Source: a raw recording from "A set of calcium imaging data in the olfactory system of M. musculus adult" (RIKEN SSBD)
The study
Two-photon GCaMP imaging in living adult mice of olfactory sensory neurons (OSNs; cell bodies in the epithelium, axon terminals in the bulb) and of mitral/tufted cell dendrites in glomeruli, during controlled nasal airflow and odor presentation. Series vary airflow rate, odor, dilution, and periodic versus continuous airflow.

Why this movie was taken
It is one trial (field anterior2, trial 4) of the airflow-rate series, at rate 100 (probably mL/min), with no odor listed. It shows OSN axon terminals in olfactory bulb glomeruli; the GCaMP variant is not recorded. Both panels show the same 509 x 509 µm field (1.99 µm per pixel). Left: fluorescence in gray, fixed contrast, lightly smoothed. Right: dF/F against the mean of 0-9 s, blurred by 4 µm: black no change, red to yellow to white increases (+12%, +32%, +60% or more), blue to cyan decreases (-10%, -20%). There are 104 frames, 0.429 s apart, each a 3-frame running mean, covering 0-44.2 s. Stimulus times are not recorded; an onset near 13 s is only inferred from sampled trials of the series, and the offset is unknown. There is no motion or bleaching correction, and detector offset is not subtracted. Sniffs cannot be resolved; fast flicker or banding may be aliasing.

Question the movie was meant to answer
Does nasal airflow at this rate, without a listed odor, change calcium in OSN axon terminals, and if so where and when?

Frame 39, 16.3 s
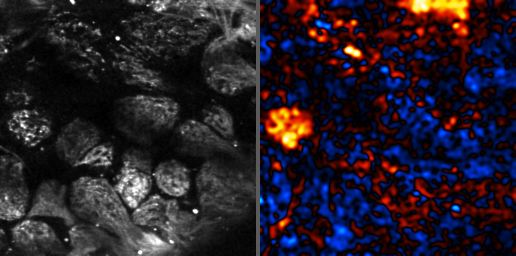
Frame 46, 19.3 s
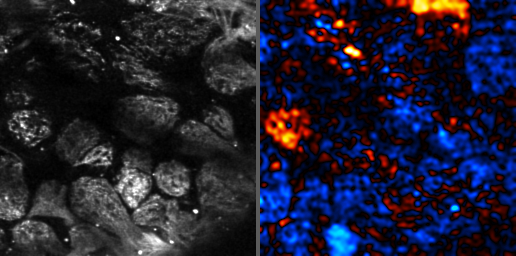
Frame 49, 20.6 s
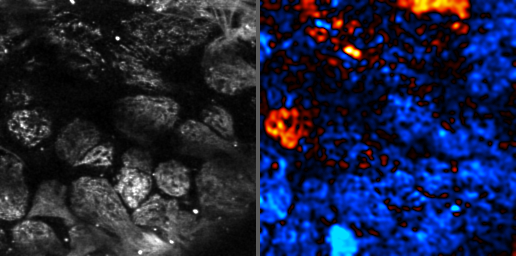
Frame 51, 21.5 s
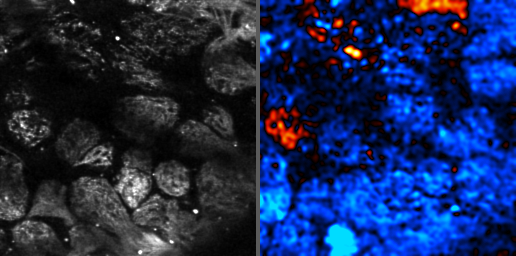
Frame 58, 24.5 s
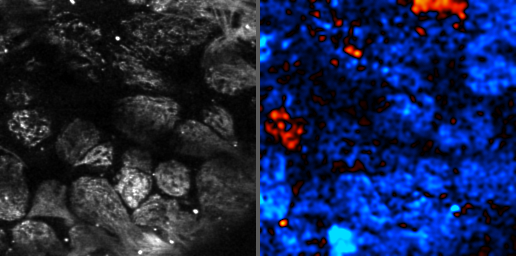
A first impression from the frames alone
Glomerulus-bounded decrease to about -20% lasts roughly as long as the strongest activations. Seen: the dip begins near 15.4 s, about two seconds after the first rises, holds near -20% from 20.6 to 24.5 s, and has blended with its neighbours by 28.3 s. The top-edge and strand responders return to baseline at 26-27 s, so the dip is close to a mirror image of the sustained rises. The paired change at the bright lower spot, a marker of tissue shift, is still strong at 28-34 s after the dip has gone, which weakens simple persistent displacement. Inference: possible causes are airflow-linked loss of tonic firing, lateral presynaptic inhibition, or a local focus change. The onset coincides with the tissue shift, so confidence is modest.

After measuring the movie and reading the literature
One smell-nerve cluster dims while air flows
In one recording of a mouse's smell centre during nasal airflow with no odour listed, one of 19 measured patches of smell-nerve endings dimmed evenly by about a fifth more than the rest for roughly ten seconds and then recovered; whether the air quieted those nerves is likely but untested.

Olfactory sensory neurons fire without odour, so the terminals gathered in a glomerulus could signal by going quieter. The question is whether one did so during nasal airflow. The tests that would settle the cause could not be run: there is one trial, no companion movie, no recorded stimulus times and no structural label.

The dimming itself is clear. The small glomerulus near the lower border loses about a third of its fluorescence at 21-24.5 s. Some 11-12% of that is field-wide and also affects dark background. Its own excess is 20-24%, depending on reference. It is the only one of 19 measured regions to fall more than 10% below the rest (-23.5%, z -14.8); the left edge is at -8%, and 15 others stay within 4.5% of the median. Frame averaging did not make it: independent frames agree to within 2%.

Its time course resembles the stimulus responses. Activations rise at 13.3-14.2 s; the dip is half developed at 16.7 s and half recovered at 26.2 s, against half-decay of the strand and top-edge responders at 24.5 and 25.3 s. The left responder fades earlier, so the dip is not a mirror image of every rise.

Movement is the main rival. A shift of 0.1-0.2 pixel starts with the dip, and its vertical part correlates with it (0.62-0.65). Yet the local vertical shift is smaller at the deepest point (-0.03 px) than when the dip has gone (-0.07 px). After the field-wide dimming is divided out, uniform scaling explains 97% of the change and shift plus blur 20%. An injected shift gives the opposite pattern, while known calcium rises in this movie give the same one, 78-94% scaling. The adjoining lobe is unchanged. Axial movement of this glomerulus alone remains possible. The weaker left-edge dip has a large shift-like part, so I do not count it as a second inhibited glomerulus.

The best reading is a fall in tonic calcium in these terminals, at about 0.8. Reduced sensory firing, a trace odour inhibiting this receptor, and presynaptic inhibition all remain open. The reported intraglomerular nature of GABA-B inhibition weakly favours the periphery.

The kind of event is known. Inhibitory responses in OSN glomeruli to odours are noted in PMC7335155, and inhalation, probably of clean air, can lower glomerular glutamate signal in PMC8059884. What is left as new is one seconds-long, single-glomerulus decrease in OSN terminals with no odour listed. The likely source paper, Iwata et al. 2017, was not readable and may already report it.

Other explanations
1. Tissue shift or focus change (about 0.13). For: onset coincides; y displacement correlates (0.62-0.65); the adjacent bead reads -5% (SD 4%) and both nearby beads correlate weakly with the dip (0.41, 0.47). Against: texture kept (r about 0.97); scaling 97% against shift/blur 20%, while an injected 0.3 px shift gives the reverse (97.5% shift, 0.4% scaling), so the test can detect motion; clear calcium rises in the same movie also fit scaling (78-94%). The dip is deepest (21.9 s) with local y shift -0.03 px and gone (28.3 s) with y shift -0.07 px. Simulated shifts to 1 px cost at most 2.9%. A z movement confined to this glomerulus is not excluded.
2. Laser, bleaching, detector or blood-related dimming (about 0.04 for the local part). Explains the shared 11-12%; not a local excess with a sharp border that reverses.
3. Presynaptic GABA-B/D2 inhibition (about 0.3). For: lags the activations and ends with them. Against: PMC7335155 says GABA-B reduction is largely intraglomerular, and this glomerulus shows no activation of its own beyond noise. Undipped neighbours (5 of 5 regions within 150 µm are above -3.3%) do not decide it, since their tonic activity is unknown.
4. Trace odour in the stream, or ending of ambient odour, acting on a tonically active receptor. Not separable from airflow.
5. Breathing or brain-state change. Expected to affect more than 1-2 of 19 regions, but not excluded.
6. Display, projection or averaging. No projection over depth is known. The 3-frame mean blurs timing by about 0.4 s; every third frame gives -23.0 to -24.6% in the dip, so smoothing did not create it. Gamma and control choice change the depth, not its sign. No saturated pixels in the glomerulus.

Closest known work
All opened as passages around search words, not whole.
Nearest by compartment: PMC7335155 (opened). Same: mouse OSN terminals in vivo, GCaMP; notes inhibitory responses are more easily detected in glomeruli than in OSN cell bodies. Differs: odours.
Nearest by stimulus: PMC8059884 (opened). Same: inhalation occasionally lowers a glomerular signal, attributed to clean air. Differs: glutamate sensor on mitral/tufted dendrites, phasic.
PMC3578271 (opened): a small odour-evoked decrease at a site in the glomerular layer, and inhibited tonically active cells, some with rebound. Differs: odour, non-specific dye.
PMC13116878 (opened): basal glomerular activity depends partly on airflow-evoked OSN spiking; a 30-minute clean-air application gave no significant group change. Differs: timescale.
PMC6597857 (opened): clean-air suppression in tufted and mitral cells. Differs: postsynaptic.
PMC7378796 (opened): OSN sniff-locking; no OSN suppression in the passages read.
Not opened, seen as citations: Inagaki 2020, McGann 2005, Pírez and Wachowiak 2008.
Left as new: a seconds-long decrease in one glomerulus's OSN terminals during airflow with no listed odour, seen once.

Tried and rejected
- Withdrawn from the first version: a "graded set" of dips (the left-edge dip is 43% shift-like); "close, more active neighbours without dips" as evidence for the periphery (the measured activated regions are 163 µm or more away, and quiet neighbours' tonic activity is unknown); rebound (two other regions are equally high late).
- The first scaling figure, 95%, included the field-wide dimming; repeated after dividing it out: 97%.
- In-plane motion as sole cause: rejected.
- "Mirror image of the rises": duration matches the strand and top edge, shape does not; the left responder is at half its peak by 21.9 s.
- Pre-dip bump: within noise. Duplicate frames: none.
- First functional mask leaked and was replaced by an ellipse. Regions in a check were hand-placed on the mean image.
- Beads as focus reference: inconclusive.
- PMC7744328 was not available; no searches left at a check.

